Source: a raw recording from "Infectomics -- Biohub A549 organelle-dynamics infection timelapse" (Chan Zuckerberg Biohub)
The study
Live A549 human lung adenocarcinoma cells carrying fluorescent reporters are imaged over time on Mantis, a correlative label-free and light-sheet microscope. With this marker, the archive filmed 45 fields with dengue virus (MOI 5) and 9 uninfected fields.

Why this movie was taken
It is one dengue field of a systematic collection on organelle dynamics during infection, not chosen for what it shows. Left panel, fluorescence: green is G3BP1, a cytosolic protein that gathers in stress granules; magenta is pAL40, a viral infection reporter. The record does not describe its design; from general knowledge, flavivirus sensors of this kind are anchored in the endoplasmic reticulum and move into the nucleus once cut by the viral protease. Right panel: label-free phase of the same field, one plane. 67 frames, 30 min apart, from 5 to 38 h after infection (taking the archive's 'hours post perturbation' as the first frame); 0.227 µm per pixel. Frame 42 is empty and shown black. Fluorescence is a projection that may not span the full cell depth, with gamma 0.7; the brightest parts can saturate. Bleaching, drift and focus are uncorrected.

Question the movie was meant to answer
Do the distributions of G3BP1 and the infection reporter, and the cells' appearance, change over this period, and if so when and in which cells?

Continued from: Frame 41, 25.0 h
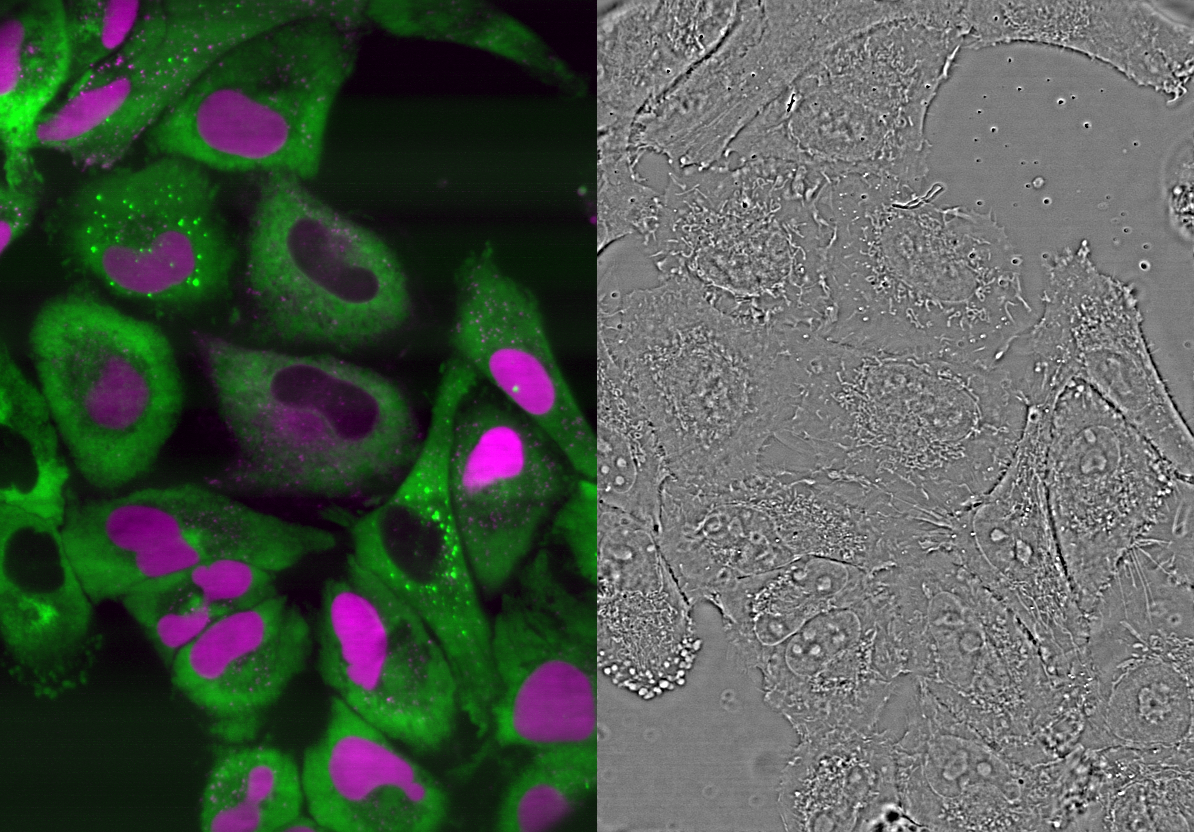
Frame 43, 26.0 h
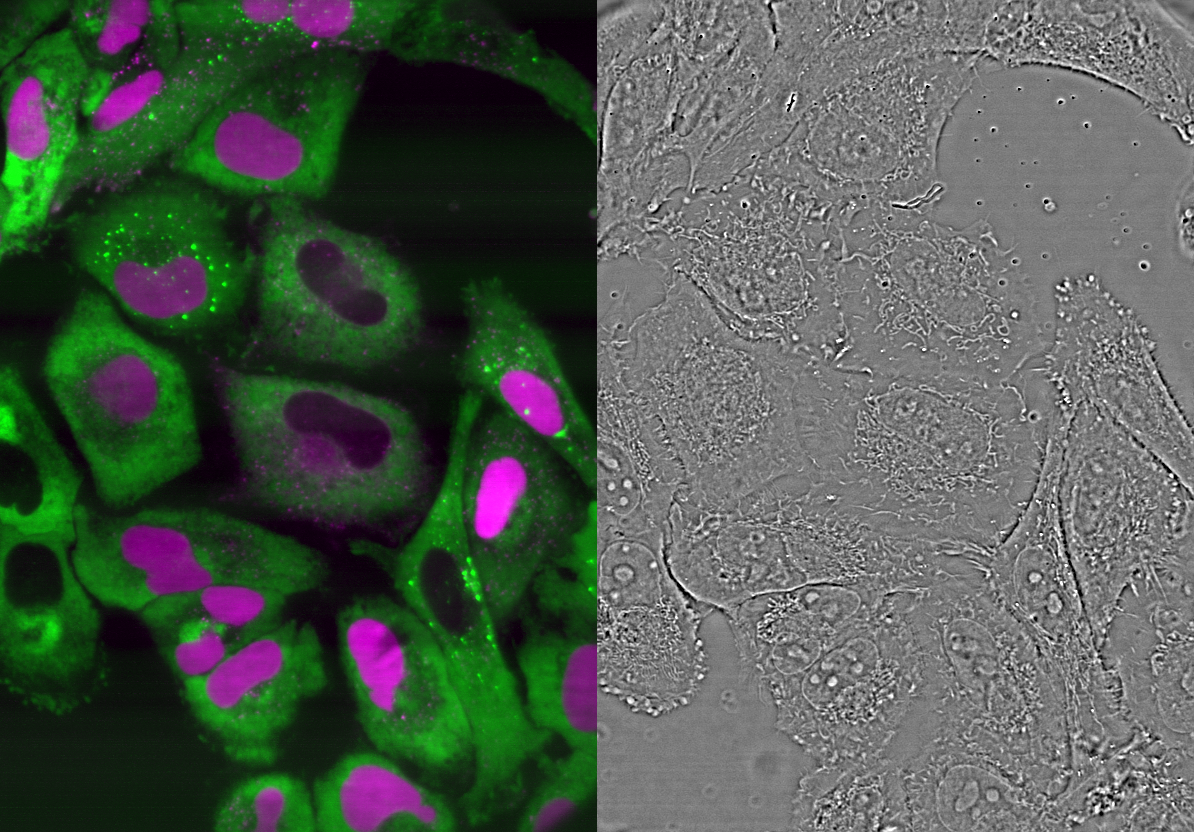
Stress-granule assembly now reaches another cell with strong nuclear pAL40: the brightest gap daughter's sister, lying just above it. At 25 h it showed little more than a single G3BP1 spot over its nucleus; by 26 h it has several cytoplasmic foci and a bright patch against the nuclear edge. Its pAL40 does not visibly rise, so reporter relocation again precedes granules here, consistent with infection later triggering translational arrest, probably through PKR. The two sisters thus diverge in granules as they did in reporter timing. Below the gap, a small cell gathers G3BP1 into an irregular patch between the two lobes of its nucleus, although local thickening could contribute.

The wedge-shaped and upper-sheet cells keep their foci, so their arrest appears prolonged. The wedge-shaped cell narrows further and slides down beside the daughter cell whose dumbbell nucleus had straightened; that nucleus is now creased, probably by mechanical folding. The wedge-shaped cell's former left-hand neighbour stays granule-free.

The brightest gap daughter's nucleus is a sharp, smooth oval again, which supports tilting or overlap rather than leakage. Its G3BP1 remains diffuse, so intense nuclear reporter still does not predict granules.

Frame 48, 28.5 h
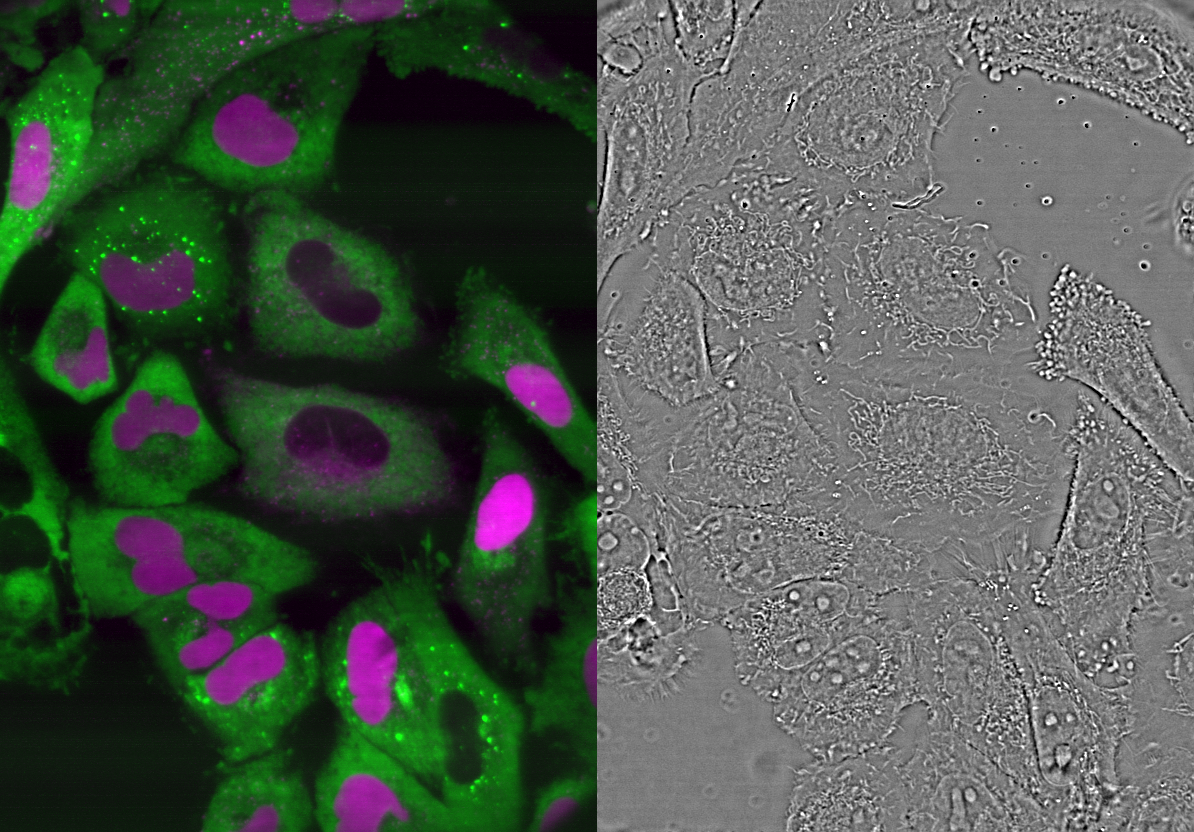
Stress-granule assembly keeps recurring and spreading. The wedge-shaped cell has moved beside the below-gap daughter whose nucleus was once dumbbell-shaped, and this daughter now forms its first granules: a ring-like G3BP1 patch at the nuclear edge at 27 h, then scattered foci around a compact patch by 27.5-28.5 h. Its nucleus was already strongly loaded with pAL40 and does not brighten. The wedge-shaped cell's earlier neighbour, which cleared its granules by 25 h, stays clear. The brightest gap daughter's sister loses its cytoplasmic foci by 27.5-28 h, while the upper-left cell gains scattered foci from 28 h. Below the gap, the small cell's patch breaks into fine foci by 27 h, favouring condensates over thickening, and the cell beneath it has gathered foci and a patch by 28.5 h. The brightest daughter gathers only a hazy perinuclear patch, possibly thick cytoplasm.

The lower-left cell vacuolates by 27.5-28 h: large compartments exclude G3BP1, and most have shrunk by 28.5 h. Swollen endosomes or ER are possible. It expresses almost no pAL40, so the reporter cannot say whether it is infected.

Division continues: one reporter-positive cell rounds at 26.5 h and yields two daughters by 27 h, whose nuclei already hold pAL40 and later indent. The wedge-shaped cell withdraws its upper extension and widens yet keeps its granules, so packing alone cannot explain them.

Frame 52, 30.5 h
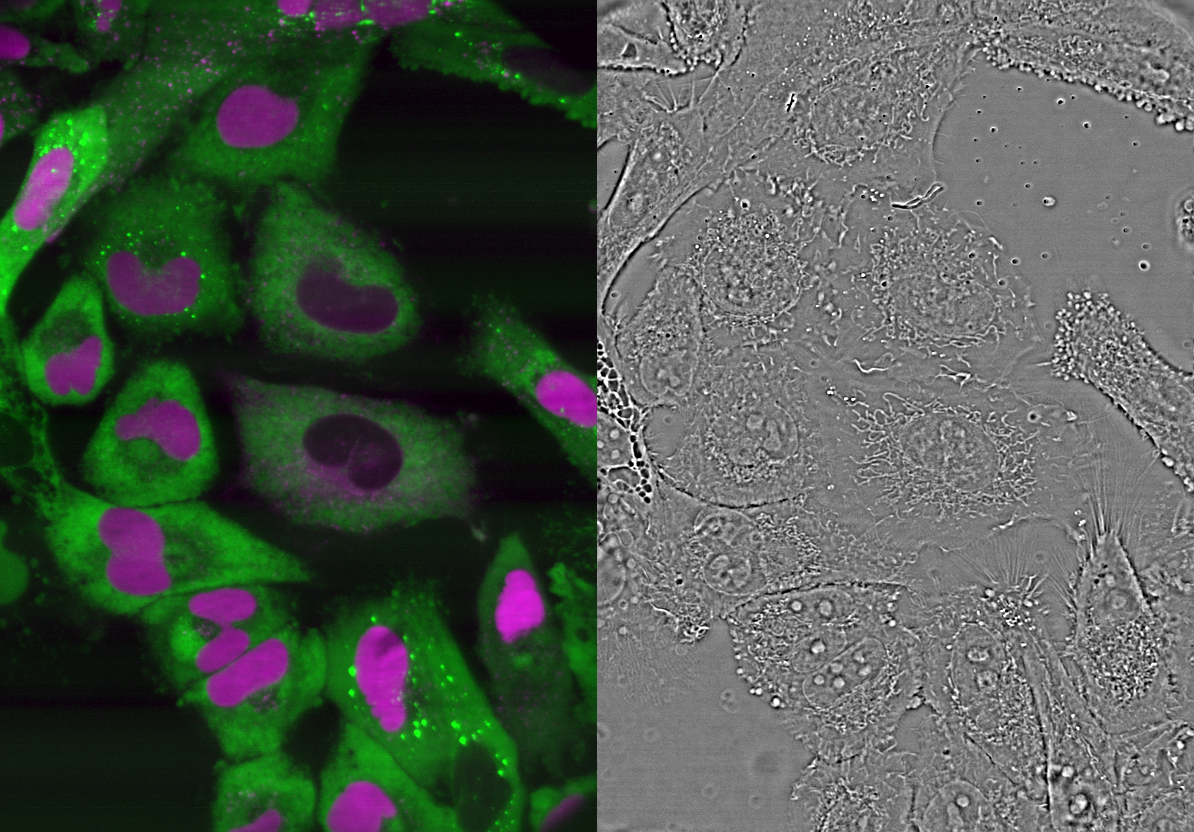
Stress-granule responses are still diverging. In the below-gap daughter beside the wedge-shaped cell, the G3BP1 patch against the nucleus breaks up by 29.5 h into discrete foci that spread through the cytoplasm and persist, suggesting that granules were redistributed under continuing arrest rather than dissolved. The wedge-shaped cell also keeps its foci. Of the two small sister cells below the gap, the lower loses most of its foci by 29.5-30 h, while the upper rebuilds a perinuclear G3BP1 patch between its nuclear lobes. The upper-sheet cell's foci are fewer and weaker by 30.5 h, so translation may be resuming there. None of these nuclei loses reporter.

The lower-left cell's recovery was only temporary: by 30 h it is foamy with vacuoles and retracting on fibres, and by 30.5 h its cytoplasm is a lacy network. Advancing cytopathic injury is likely; with almost no reporter expressed, its link to infection remains unproven.

The brightest gap daughter retracts its upper extension between 30 and 30.5 h, leaving fibres. Its nucleus shrinks in outline and becomes irregular, probably under contractile squeezing, but retains intense pAL40. Its perinuclear G3BP1 patch fades without forming granules.

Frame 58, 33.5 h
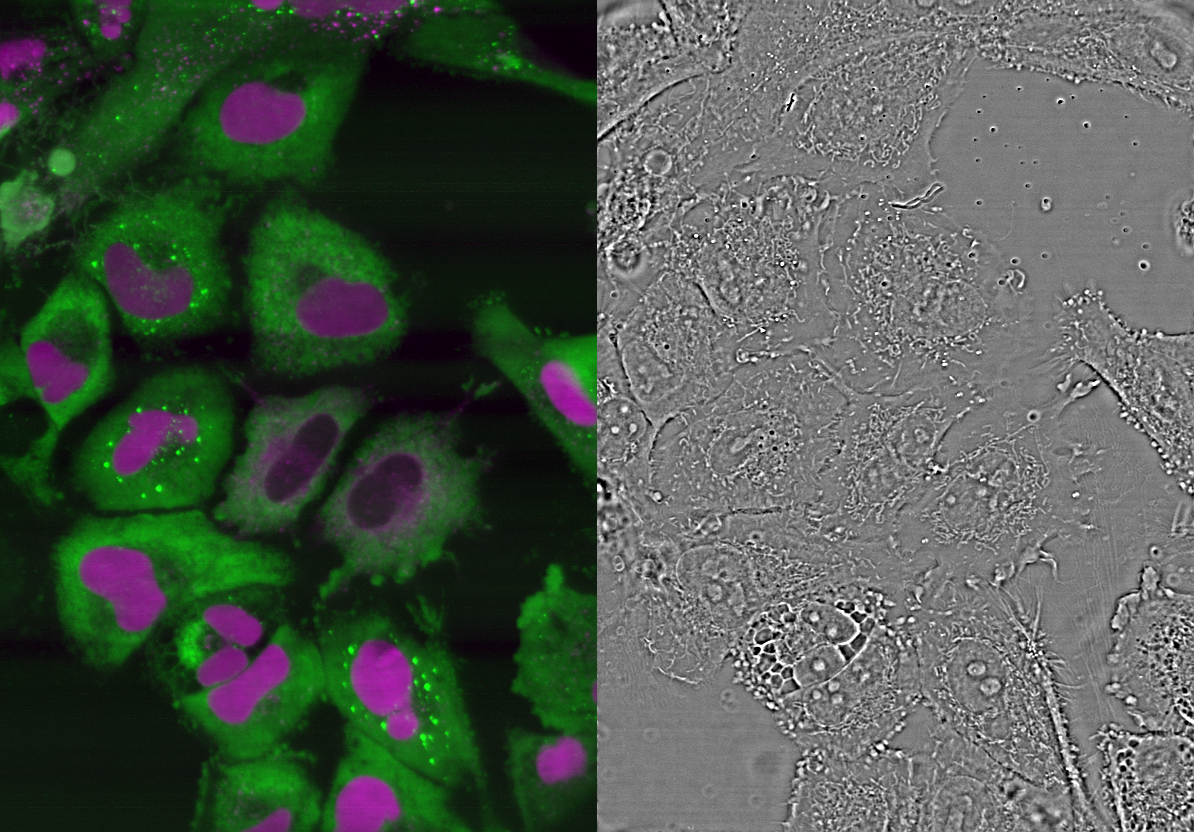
The brightest gap daughter, after some eighteen hours of intense nuclear pAL40, collapses. Between 31 and 31.5 h it pulls off its long retraction fibres and becomes a compact, blebbing and then vacuolated cell at the lower right. Its visible nuclear signal drops by 32.5 h but partly returns at 33 h, so a thick cell lifting out of the imaged depth explains the dip better than reporter loss. Injury late in infection is likely, though not proven, and it came without distinct granules.

A very late pAL40 response begins in the large cell beside the granule-bearing upper-sheet cell: its nucleus was low at 30.5 h and stands well above the cytoplasm by 33.5 h, without division or shrinkage. Late protease cleavage is likely. Its G3BP1 stays diffuse. The low-reporter cell beneath, its sister from the 10 h division, rounds by 32 h and divides by 33 h; both daughters' nuclei stay low, so mitosis alone does not load reporter.

The upper-left cell, with strong nuclear pAL40 and granules, collapses abruptly at 32.5 h into G3BP1-bearing remnants. Below the gap, the upper of the two small cells fills with vacuoles from 31 h, perhaps swollen ER.

Granules form by 33 h in a daughter of the 26.5 h mitosis and strengthen again in the upper-sheet cell, so its apparent recovery was temporary. The below-gap daughter keeps its foci while its nucleus pinches off a lobe.

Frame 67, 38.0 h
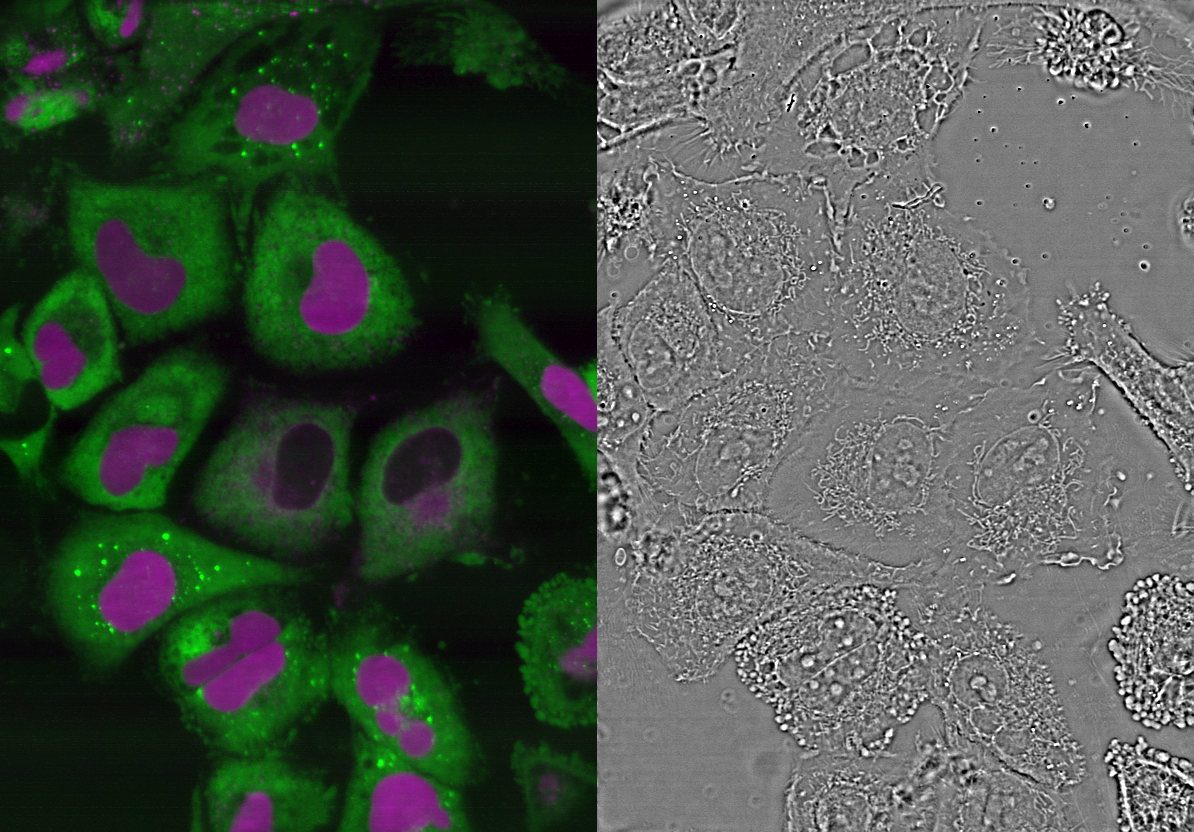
The late pAL40 response strengthens: the large upper-sheet cell's nucleus keeps brightening to 38 h without shrinking, while G3BP1 stays diffuse. The two daughters beneath it, from its sister, stay low in nuclear reporter, so the gain is cell-specific and continuing protease cleavage remains likely.

Granule turnover continues. The granule-bearing upper-sheet cell clears its foci by 34-35 h and the cell below it by about 37 h, both keeping nuclear pAL40. The wedge-shaped cell's former neighbour, granule-free since 25 h, assembles foci again from 37.5 h, so arrest can recur in one cell after a pause of about twelve hours. The reporter-positive cell at the top vacuolates by 35 h, before G3BP1 foci appear at 36.5 h, so vacuoles need not follow granules.

Below the gap, large vacuoles shrink by 35 h and the separated nuclear lobes close up, suggesting vacuole pressure had parted them, though the margin stays blebbed. The long-arrested daughter loses many of its foci as its nucleus becomes more lobed.

A cell at the upper edge of the gap collapses into blebs by 36 h without strong nuclear pAL40, probably dying. At the lower right, what is probably the brightest gap daughter stays compact, blebbed and vacuolated; its nuclear pAL40 falls unevenly to near background by 37.5-38 h. Membrane or nuclear leakage is possible, but so is drifting out of the imaged depth.

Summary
In other work, dengue's NS2B-NS3 protease cuts ER-anchored sensors, which then enter nuclei from about 8 h, with half-maximum near 14 h (PMC9640912), while stalled translation initiation drives G3BP1 into stress granules. Here, pAL40 is punctate and its haze about equal in nucleus and cytoplasm at 5 h. A lower-right cell begins loading its nucleus at 7.5-8 h, its group follows by 10.5 h, and many cells by 13 h; the typical nucleus rises from 1.1 to 2.7 times its cytoplasm by 13 h and about tenfold by 18.5 h, while the cytoplasm empties. One gap daughter becomes brightest. Stragglers respond at 17-21 h and 30.5-38 h, and one lineage stays low. Cells keep dividing, and daughters of loaded cells reload within about an hour. Granules appear in one cell at 7.5-9.5 h, which dies by 11 h, in others from 15.5-17 h, and widely from 22 h; they dissolve, re-form or persist for hours. Vacuolation and collapse become frequent after 27 h.

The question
Largely answered. Both distributions change, cell by cell. Nuclear pAL40 rises from 7.5-8 h and in most reporter-expressing cells by 16.5 h. G3BP1 condenses in single cells at 8 and 15.5-20.5 h, and in several from 22 h, with diffuse neighbours throughout. Phase shows vacuolation at 27.5-35 h and later, and collapse at 11, 31.5, 32.5 and 36 h. In two uninfected fields nuclei stayed mostly at or below cytoplasm and no comparable granule wave or vacuolation was seen; a dengue field in another well showed the same nuclear shift. Infection is therefore the likely cause for the population. Single cells remain uncertain, because no independent viral marker is present and cells such as the wedge-shaped and lower-left ones express too little reporter to judge. Blebbing and lobed nuclei also occur uninfected.

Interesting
First, reporter onset spans about 23 h in one field, and sisters differ: gap sisters by a few hours, and the upper-sheet sisters by a late response against none. Uneven virus uptake or slow replication in some cells, or later spread, could explain this. I am confident of the timing, not the cause. Test with NS3 and dsRNA staining after tracking, and across doses.

Second, granules do not follow nuclear reporter in a fixed way. In the upper-sheet cell, the gap daughter's sister and the below-gap daughter, reporter came hours earlier; the brightest gap daughter never forms distinct granules; the first granule cell had hardly any reporter shift. The former neighbour of the wedge-shaped cell forms granules at 22 h and again at 37.5 h. RNA sensing by PKR with viral suppression or GADD34 feedback could explain this. Test with phospho-eIF2α, NS3 staining and PKR knockout.

Third, vacuolation can partly reverse, and in the top cell it precedes granules (35, then 36.5 h). Swollen ER or endosomes are possible. The order is clear in that cell, the origin unknown. Test with ER and endosome markers, and a dengue replication inhibitor.

